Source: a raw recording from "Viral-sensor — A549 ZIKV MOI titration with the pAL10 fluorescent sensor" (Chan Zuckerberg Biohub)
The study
Live A549 human lung adenocarcinoma cells carrying a fluorescent Zika-virus sensor were filmed on a Dragonfly confocal in an uninfected control well and in wells given Zika virus at MOI 0.2, 1 or 5, with 16 fields per condition.

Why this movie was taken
It is one field of the MOI 1 well (05) in this titration, part of a viral-sensor timelapse effort; it was not chosen for what it shows. Left: pAL10 fluorescence (white), an archive projection that may not span the full cell depth, gamma 0.7, fixed contrast; the brightest parts can saturate. Right: reconstructed label-free phase of the same field, one plane. From general knowledge, not the record, such sensors are anchored in the endoplasmic reticulum and move into the nucleus once cut by the viral protease. There are 100 frames, 30 min apart, 0 to 49.5 h after the first frame; time since infection is not recorded. Scale 0.412 µm per pixel. Bleaching, drift and focus are uncorrected. Fields of one well may overlap and are not independent replicates.

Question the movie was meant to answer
Does the brightness or location of the sensor signal change in cells given virus at MOI 1, and if so when and in which cells?

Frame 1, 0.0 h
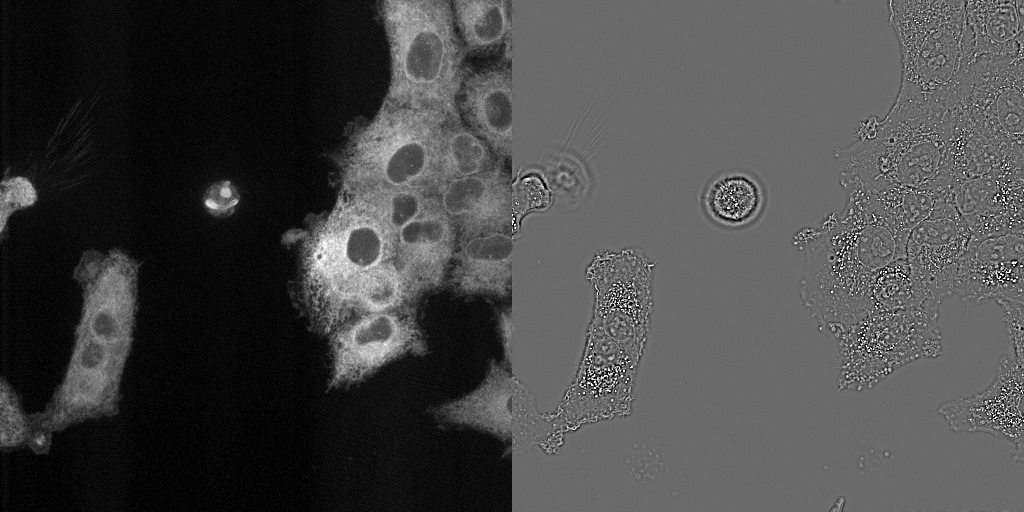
These A549 lung epithelial cells carry a sensor for Zika infection that appears to sit on the endoplasmic reticulum. In most cells it outlines a lacy network that thins toward the spread edges and forms a rim around the nucleus, as expected because the nuclear envelope is continuous with the ER. In other work, Zika translates its polyprotein at the ER, where the viral protease NS2B-NS3 cuts it into working proteins. A sensor of this type is cut by the same enzyme, freeing its fluorescent part to enter the nucleus (PMC9640912), so a dark nucleus filling with signal would report protease activity.

At this point the attached cells show no clear sign of cutting: their nuclei are darker than the surrounding cytoplasm. They could be uninfected, or infected but not yet making enough protease; time since infection is unknown. Brightness differs between neighbours, probably reflecting unequal expression, so each cell is best compared with itself.

The cells form a cohesive island with ruffled free margins, beside a few separate cells. One isolated cell is a smooth, intact sphere that holds its sensor in compact clumps instead of a network. It could be in mitosis, not yet attached, or dying; one frame cannot tell. Its clumps should not be read as protease-driven nuclear entry, and nothing here ties its state to the virus.

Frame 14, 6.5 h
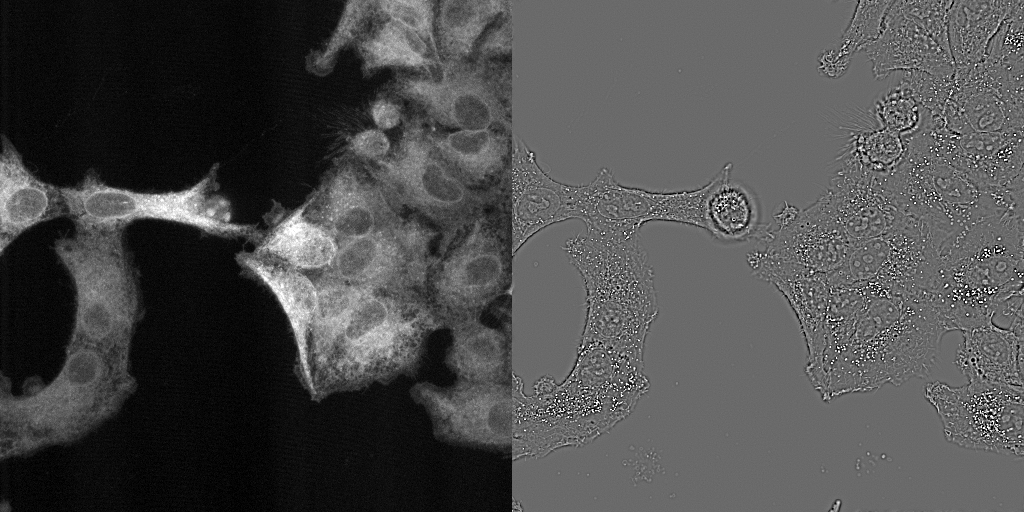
The A549 cells are still migrating and dividing, with no clear protease signal yet. A bright cell at the island's free margin was spread at 4.5 h, rounded and two-lobed with retraction fibres at 5.5 h, and by 6.5 h two similarly bright cells were spreading in its place. This is almost certainly mitosis. Two more cells divide nearby: one at the island's top is round around a dark chromosome plate at 4.5 h and split by 5.0 h, and one on the upper margin shows an irregular chromosome-like zone at 6.0 h and is a small rounded pair at 6.5 h. Rounding alone is therefore not virus-induced damage here.

Nuclei are greyer than at the start in many cells, but they varied from frame to frame while keeping bright rims. ER above or below the nucleus, or a focus shift, could explain this as well as early cutting. The new daughters' fairly bright nuclei are equally ambiguous because the cells are compact.

An elongated cell extended across the gap from the field's edge, abandoned one thin process, and now touches the isolated round cell and approaches the island. That round cell has stayed a sphere for 6.5 h, far longer than the divisions around it take, so it is either arrested or failing; it has not yet shown which.

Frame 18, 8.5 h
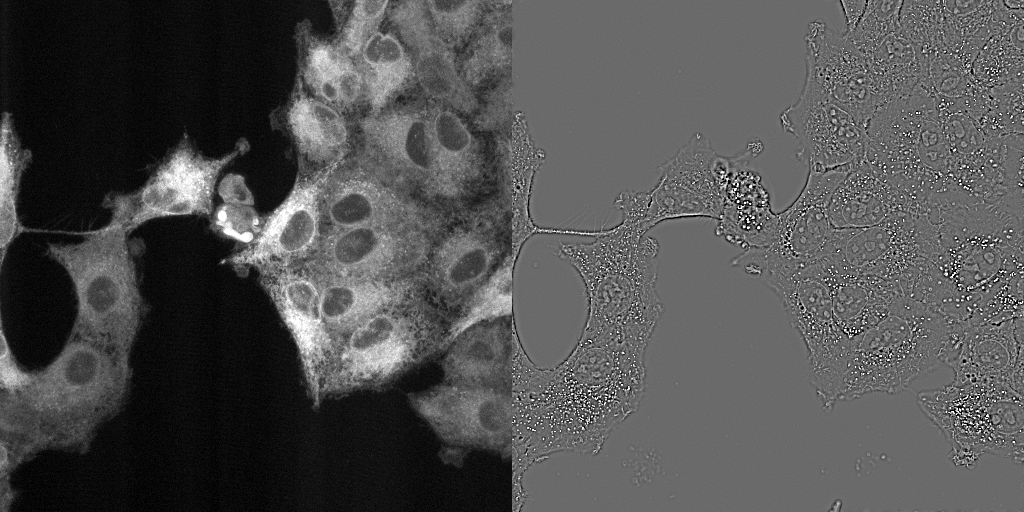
The isolated round cell now comes apart, through either a late division or fragmentation. It was still a smooth sphere at 7.5 h, split into two main lobes with blebs by 8.0 h, and by 8.5 h is two bodies pressed together along a straight border between its neighbours. The upper body holds a dark nucleus-like zone; intense sensor clumps gather along the edge of the lower. Apoptosis could give such lobes, but two bodies of similar size meeting at a clean border fit a delayed cytokinesis at least as well. The clumps do not report protease activity, and nothing ties this behaviour to Zika.

The rounded pair on the island's upper margin respread from 7.0 h into two attached cells with nuclei, supporting mitosis. One seems to have several nuclear profiles, perhaps a lobed or fragmented nucleus after division.

The elongated cell drew away from its neighbour, leaving a thin tether, touched the island around 7.0–7.5 h, then pulled back into a compact shape.

Nuclei darkened at 7.0 h, greyed, then darkened again by 8.5 h, including in the bright new daughters. This reversal favours focus or overlying ER over cutting: no sustained nuclear entry yet.

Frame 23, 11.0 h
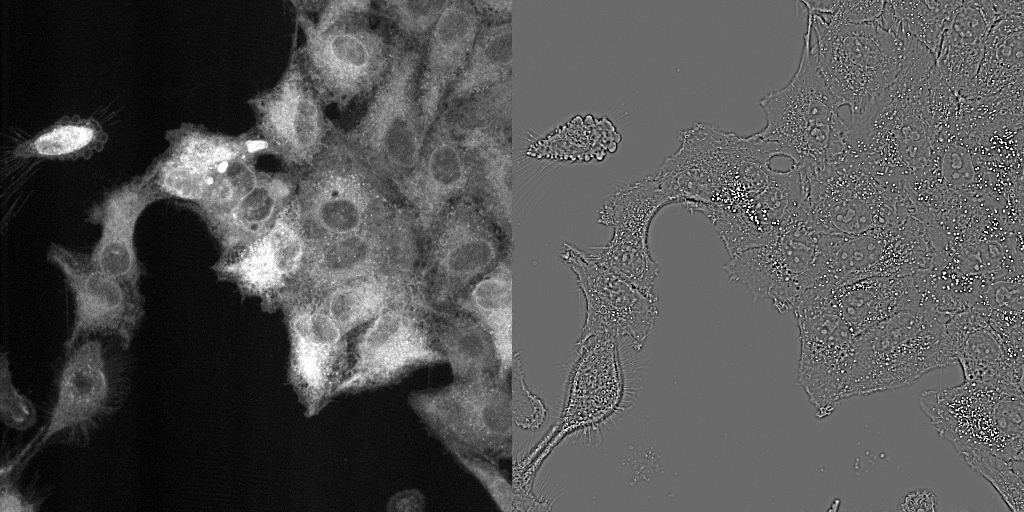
The A549 cells are still dividing, and one mitosis reads clearly in the sensor. The upper dim cell of the strand had an intact nucleus at 9.0 h. At 9.5 h it shows two dark bars, probably separating chromosomes excluding the ER, and by 10.0 h it had split. By 10.5 h both daughters had rimmed, darker nuclei, so the sensor stayed largely outside. Its lower neighbour pulls in by 11.0 h, leaving retraction fibres, probably entering mitosis.

The isolated round cell was alive and was probably completing a delayed mitosis. Its two bodies stay side by side, flatten against the neighbouring cells, and by 10.5 h each contains a dark, rimmed nucleus. Because rims re-form around nuclei that exclude the sensor, engulfed remains are now unlikely. Intense clumps persist at their edges, so some sensor may be aggregated.

A bright cell drags itself free of its tether and contracts, with blebs and trailing fibres. Many nuclei dark at 10.5 h are greyer at 11.0 h, repeating the earlier fluctuation rather than showing sustained protease-driven entry.

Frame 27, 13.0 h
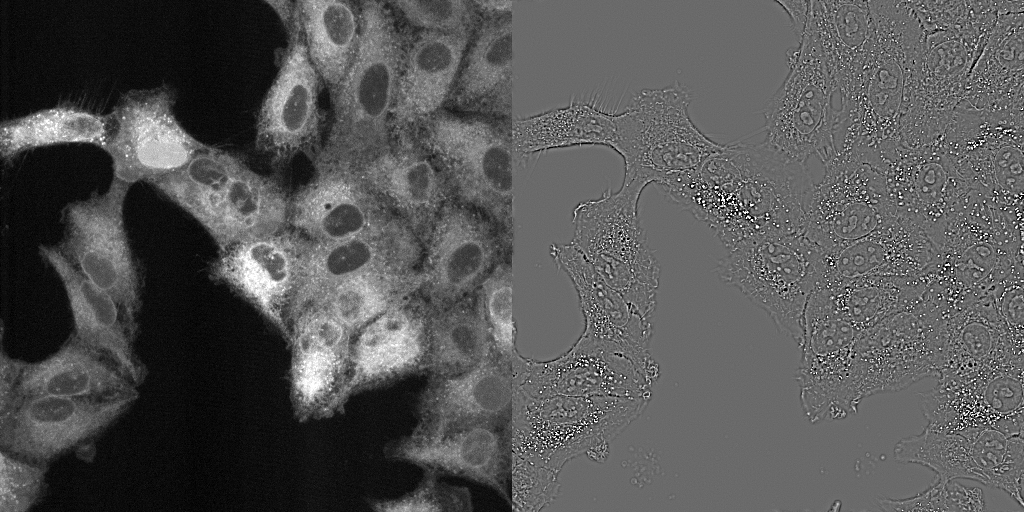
One A549 cell now gives the first convincing sign that the sensor is being cut. In the bright cell at the strand's tip, the nucleus was mottled and rimmed at 11.0 h, matched its cytoplasm and filled more evenly by 11.5 h, outshone it from 12.0 h, and is about twice as bright by 13.0 h, its rim hardly distinct. Signal probably freed from the ER is accumulating there, as expected if NS2B-NS3 is active. Neighbouring nuclei still swing between grey and dark, and most are dark at 13.0 h, so a field-wide focus shift cannot explain it. Overlying ER or a leaky nuclear envelope remain possible. This cell remains spread and attached.

The formerly round cell beside it has become one flat cell. From 11.5 h its two dark, lobed nuclei lie together with no border between them, so its delayed mitosis probably ended in failed cytokinesis and a binucleate cell. The intense clumps around it shrink to small puncta by 12.0 h.

The fibre-bearing lower strand cell became two flattening cells with dark nuclei, confirming mitosis without nuclear entry. The blebbing free cell was not dying: it repeatedly respread and contracted, then elongated against the tip cell by 13.0 h.

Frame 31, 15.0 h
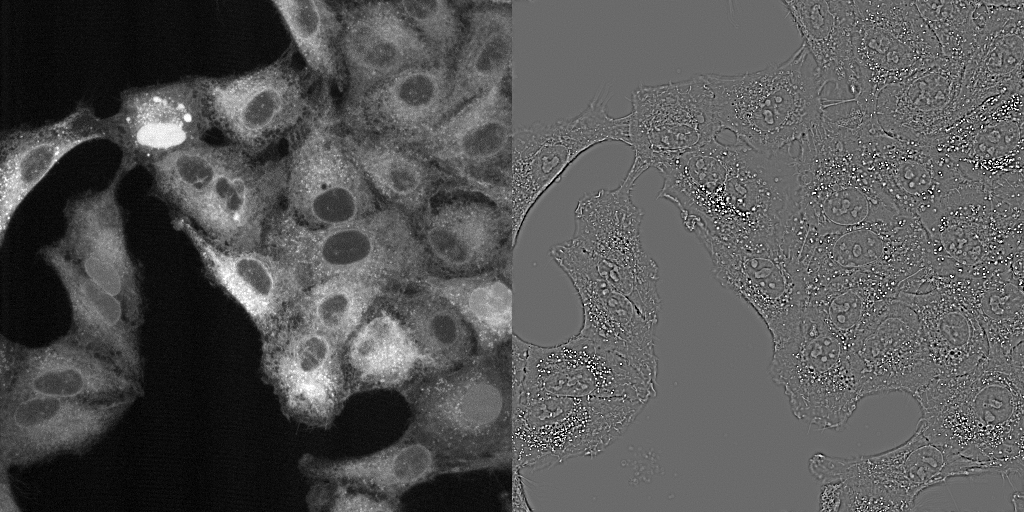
The tip cell's sensor is now being cut on a large scale, strengthening the earlier call. After a short plateau its nucleus brightens steadily from 13.5 to 15.0 h, by about a third, and ends nearly three times as bright as its surroundings, while the ER haze around it thins. It is still below the display ceiling, so this rise is real and not hidden by saturation. That opposite change fits NS2B-NS3 releasing sensor from the ER into the nucleus. A mere focus shift fits poorly: neighbouring nuclei greyed at 13.5 h and were dark again at 14.0 h, but this one kept filling.

The remaining cytoplasmic signal gathers beside the nucleus, as a strand at 14.5 h and round globules by 15.0 h. Flaviviruses are known to remodel the ER near the nucleus, so these may be rearranged membranes, though sensor aggregates are equally possible. The cell is still attached.

Two cells in the lower part of the island, away from the tip cell, probably follow: their nuclei become evenly brighter than their cytoplasm by 14.5–15.0 h, while the nucleus between them stays dark. A bright island cell has meanwhile migrated to the tip cell, its nucleus still dark.

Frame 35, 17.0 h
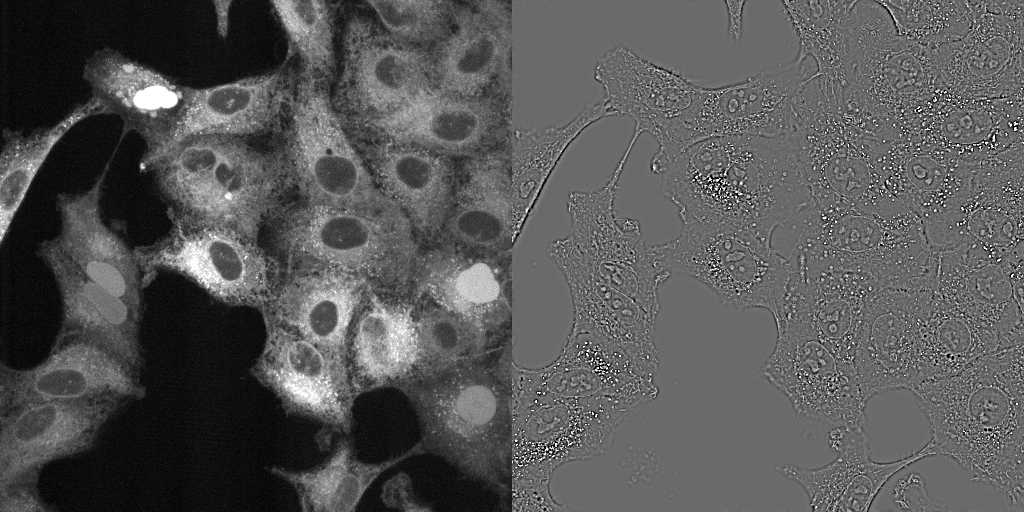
Sensor cutting is probably now under way in at least five nuclei. In the lower island, the cell at the field's edge fills its nucleus steeply from 15.5 h, and by 17.0 h it is a nearly uniform, intense body. The other early responder brightens more modestly, while the nucleus between them remains dark. Two adjacent nuclei in the dim strand across the gap, barely brighter than their cytoplasm at 15.0 h, become evenly brighter and lose their distinct rims by 17.0 h. They are probably sisters from an earlier division, which could explain their similar timing through inherited infection.

Other nuclei grey at 15.5 and 16.5 h but darken again at 16.0 and 17.0 h; these stay filled, favouring NS2B-NS3 release over focus.

The tip cell remains attached and motile, extending a new protrusion. Its nucleus looks indented at 17.0 h among persistent globules, perhaps deformed by them, but one frame does not establish injury. Its contacting neighbours keep dark nuclei, so contact has not yet produced visible sensor entry.

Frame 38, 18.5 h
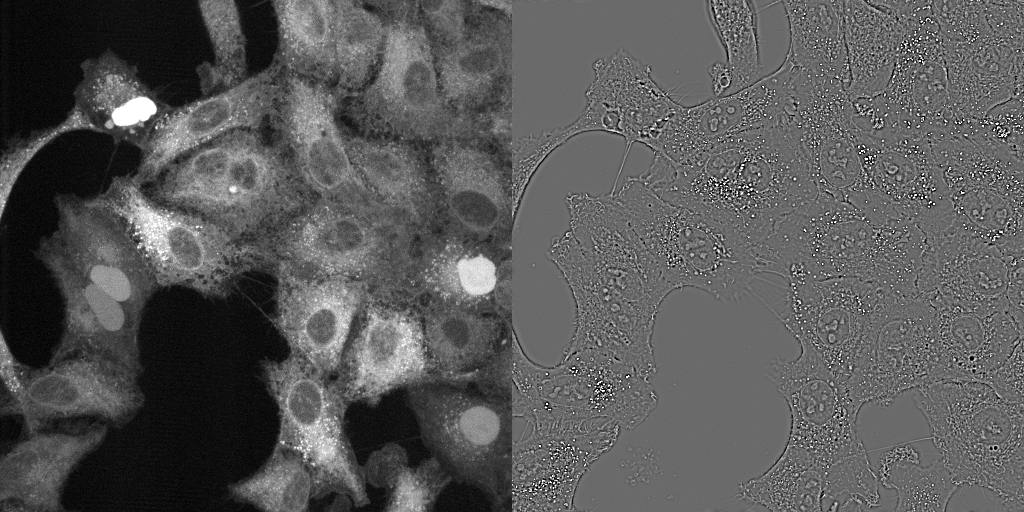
Sensor cutting has not visibly spread to new cells, but the nuclei that had filled stay filled: the tip cell, both early responders in the lower island and the strand pair. Most other nuclei are dark at 17.5 h and greyer with persistent rims at 18.5 h, the same fluctuation as before. The responders' stability suggests that released sensor is retained in the nucleus. The strand nuclei lie side by side with no clear border between them, so a single binucleate cell sharing cytoplasm now seems as plausible as the separate sisters I proposed.

Cells with strong nuclear signal remain attached and mobile. The tip cell pulls away from its right-hand neighbour, contracts by 18.0 h, leaving thin fibres, then partly respreads; its large globules give way to finer puncta. Round, vacuole-like outlines appear in its phase image at 18.5 h, perhaps early virus-induced stress, though one frame cannot establish this.

Meanwhile, a bright island cell migrates against the strand, broadening their contact and drawing out retraction fibres behind it. Its nucleus shows no sustained filling.

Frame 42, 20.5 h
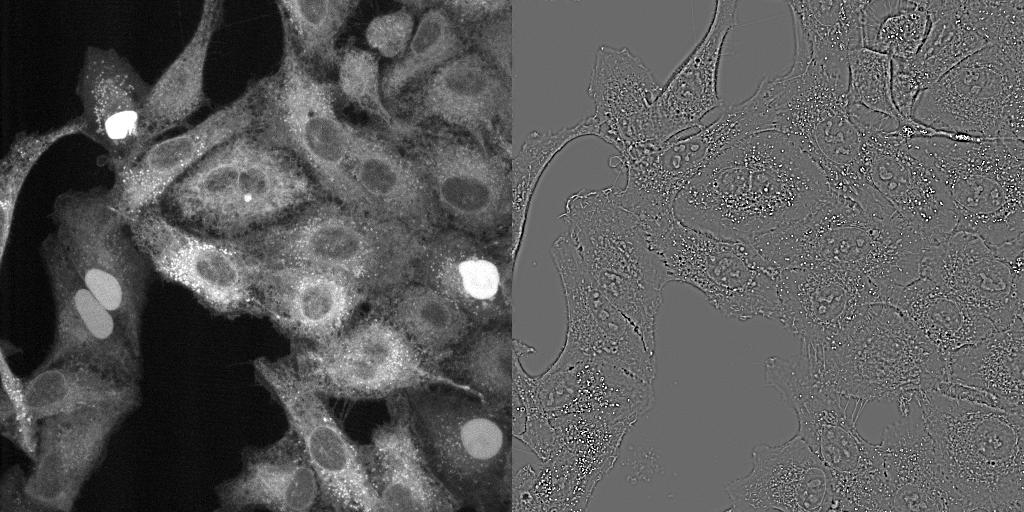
Sensor cutting deepens in cells already responding, but no new nucleus convincingly fills. The early responder at the lower island's edge brightens in every frame from 18.5 h and is almost at the display ceiling by 20.5 h, and the strand pair stays evenly filled. Elsewhere nuclei are strikingly dark at 19.0 h, then greyer with rims intact. Bright bars inside some dark nuclei at 19.0 h are probably nuclear-envelope folds carrying ER, so mottled nuclear signal need not be freed sensor.

The tip cell rounds in by 20.0 h and respreads by 20.5 h. Its saturated nucleus becomes more compact and ragged along one side, through condensation, deformation or simply turning. The vacuole-like outlines have faded, weakening my stress reading.

The bright migrating cell extends a lamella into the island, bridging their gap by 19.5–20.0 h, while a lower cell pulls away. Two compact cells emerge at the island's top, through division or contraction.

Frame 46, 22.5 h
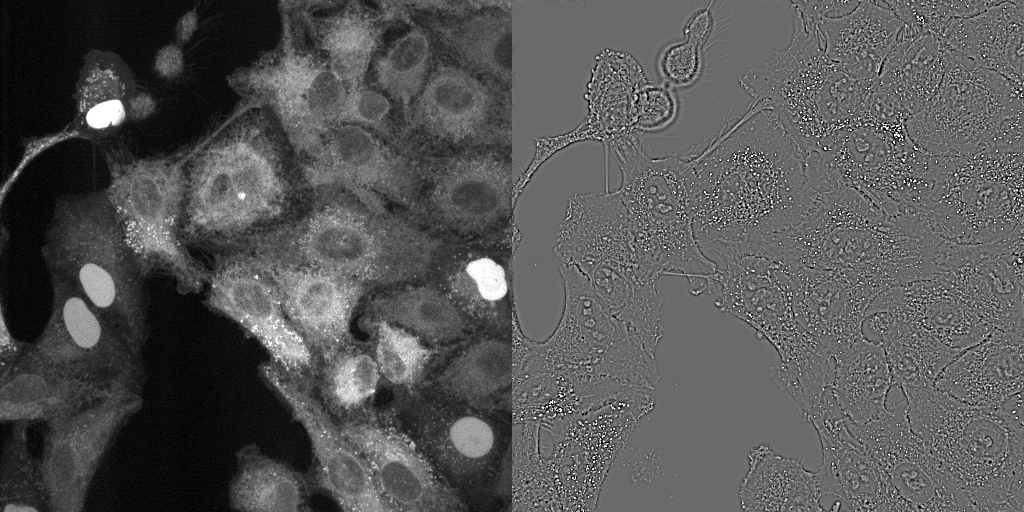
Sensor cutting stays confined to the cells already responding. Both early responders and the strand pair keep filled nuclei, while most other nuclei are dark at 21.0 h and grey again by 21.5 h. The tip cell's nucleus becomes deeply notched by 21.5 h, and the brightest lower-island nucleus is lobed by 22.5 h. Strongly responding nuclei may therefore be deforming, though turning could contribute. The tip cell also rounds in.

Its elongated neighbour changes more abruptly: still spread at 21.5 h, it narrows by 22.0 h and by 22.5 h is a string of rounded, dim bodies lifted off the substrate, with trailing fibres. Apoptotic fragmentation or extreme contraction would fit. It showed no sustained nuclear filling beforehand, so nothing ties this to cutting.

A bright cell below the island centre divides: its ER parts around two dark chromosome-like bars at 21.0 h, a furrow pinches by 21.5 h, and two compact daughters are separate at 22.0 h. By 22.5 h they have darker nuclear regions, so the sensor was not retained there after mitosis.

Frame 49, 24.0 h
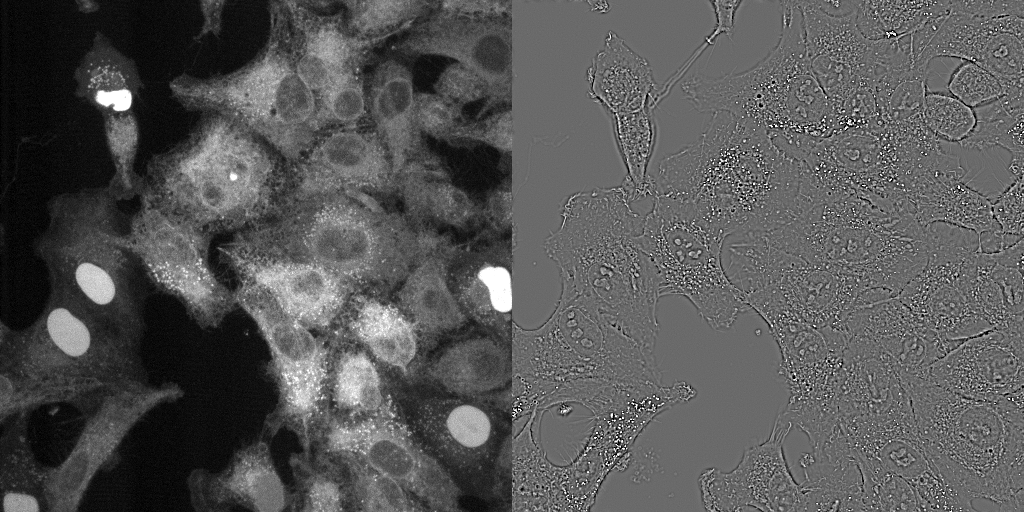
The narrowed neighbour was probably contracting rather than dying, so apoptosis now looks unlikely. At 23.0 h its rounded parts draw apart along a thin tether. The part beside the tip cell then lengthens into a spindle that reaches the strand by 24.0 h, while the other part spreads at the field's edge. With no clear nucleus in the spindle, either a division or a torn-off cytoplasmic fragment could explain the two parts.

The tip cell has lost its long process and rounds up with a blebbed surface at 23.0 h, then partly respreads. Its saturated nucleus looks split at 23.5 h but continuous again at 24.0 h, which favours lobing or turning over lasting fragmentation.

At the island's upper right, a spread cell becomes compact at 23.5 h, and two compact cells lie there by 24.0 h, probably from mitosis. The established responders stay filled. A lower-margin nucleus turns evenly grey, possibly early cutting, but it needs to persist.

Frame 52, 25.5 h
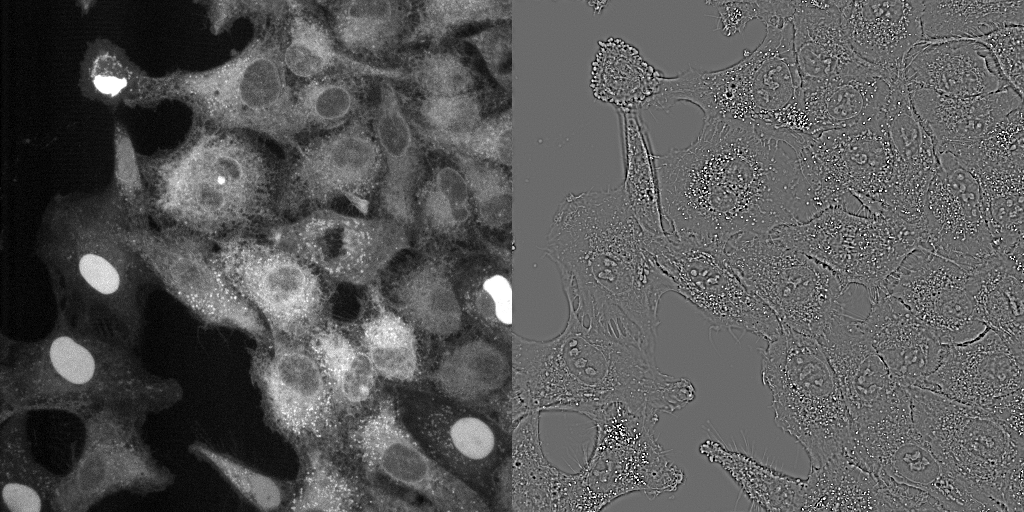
Sensor cutting advances little in the established responders, while the tip cell again becomes rounded and blebby. Its nucleus is still saturated and its puncta crowd around the nucleus by 25.5 h. Because it has respread before, this may be contraction rather than death. A bright neighbour with a dark nucleus reaches it by 25.0 h and broadens the contact. The spindle beside it shows an evenly grey oval from 24.5 h, so it probably has a nucleus after all, which favours cell over fragment.

The two filled strand nuclei move well apart, making separate sisters likelier again than one binucleate cell. A third filled nucleus at the strand's corner was already bright at 24.0 h and missing from my counts. The lower-margin candidate stays evenly grey as its cell narrows, modestly strengthening the case for cutting.

A central island cell probably enters mitosis: its rimmed nucleus at 25.0 h gives way to an irregular dark zone at 25.5 h. The compact upper-right pair flattens, supporting recent division.

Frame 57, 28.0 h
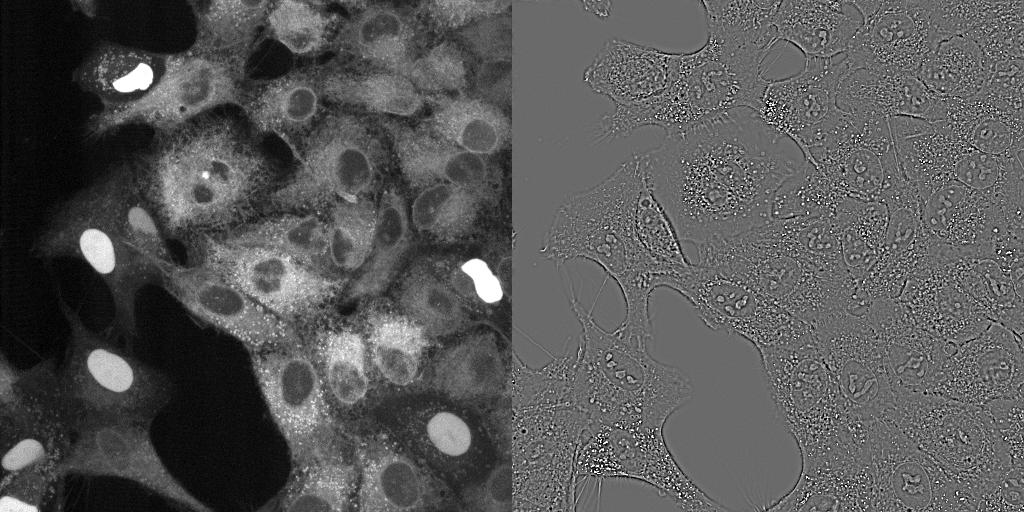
Sensor cutting probably reaches one more cell, the spindle beside the tip cell. It lets go of the tip cell by 26.5 h and settles against the strand. From then through 28.0 h its oval nucleus stays brighter than its cytoplasm, with no distinct rim, even as other nuclei swing between grey and dark. This fits modest NS2B-NS3 activity, though the compact shape still makes overlying ER possible.

The tip cell stays rounded to 26.0 h, then respreads along its bright neighbour by 28.0 h, so its rounding was contraction rather than death despite a saturated nucleus. The neighbour's nucleus remains unfilled.

The central island cell did divide: two round daughters at 26.0 h flatten by 27.0 h, with irregular but dark, rimmed nuclei that exclude the sensor.

The established responders stay filled. The lower-margin candidate leaves the field after 26.0 h, so its cutting stays unresolved. A saturated nucleus at the strand's corner by 28.0 h has probably moved in already filled.

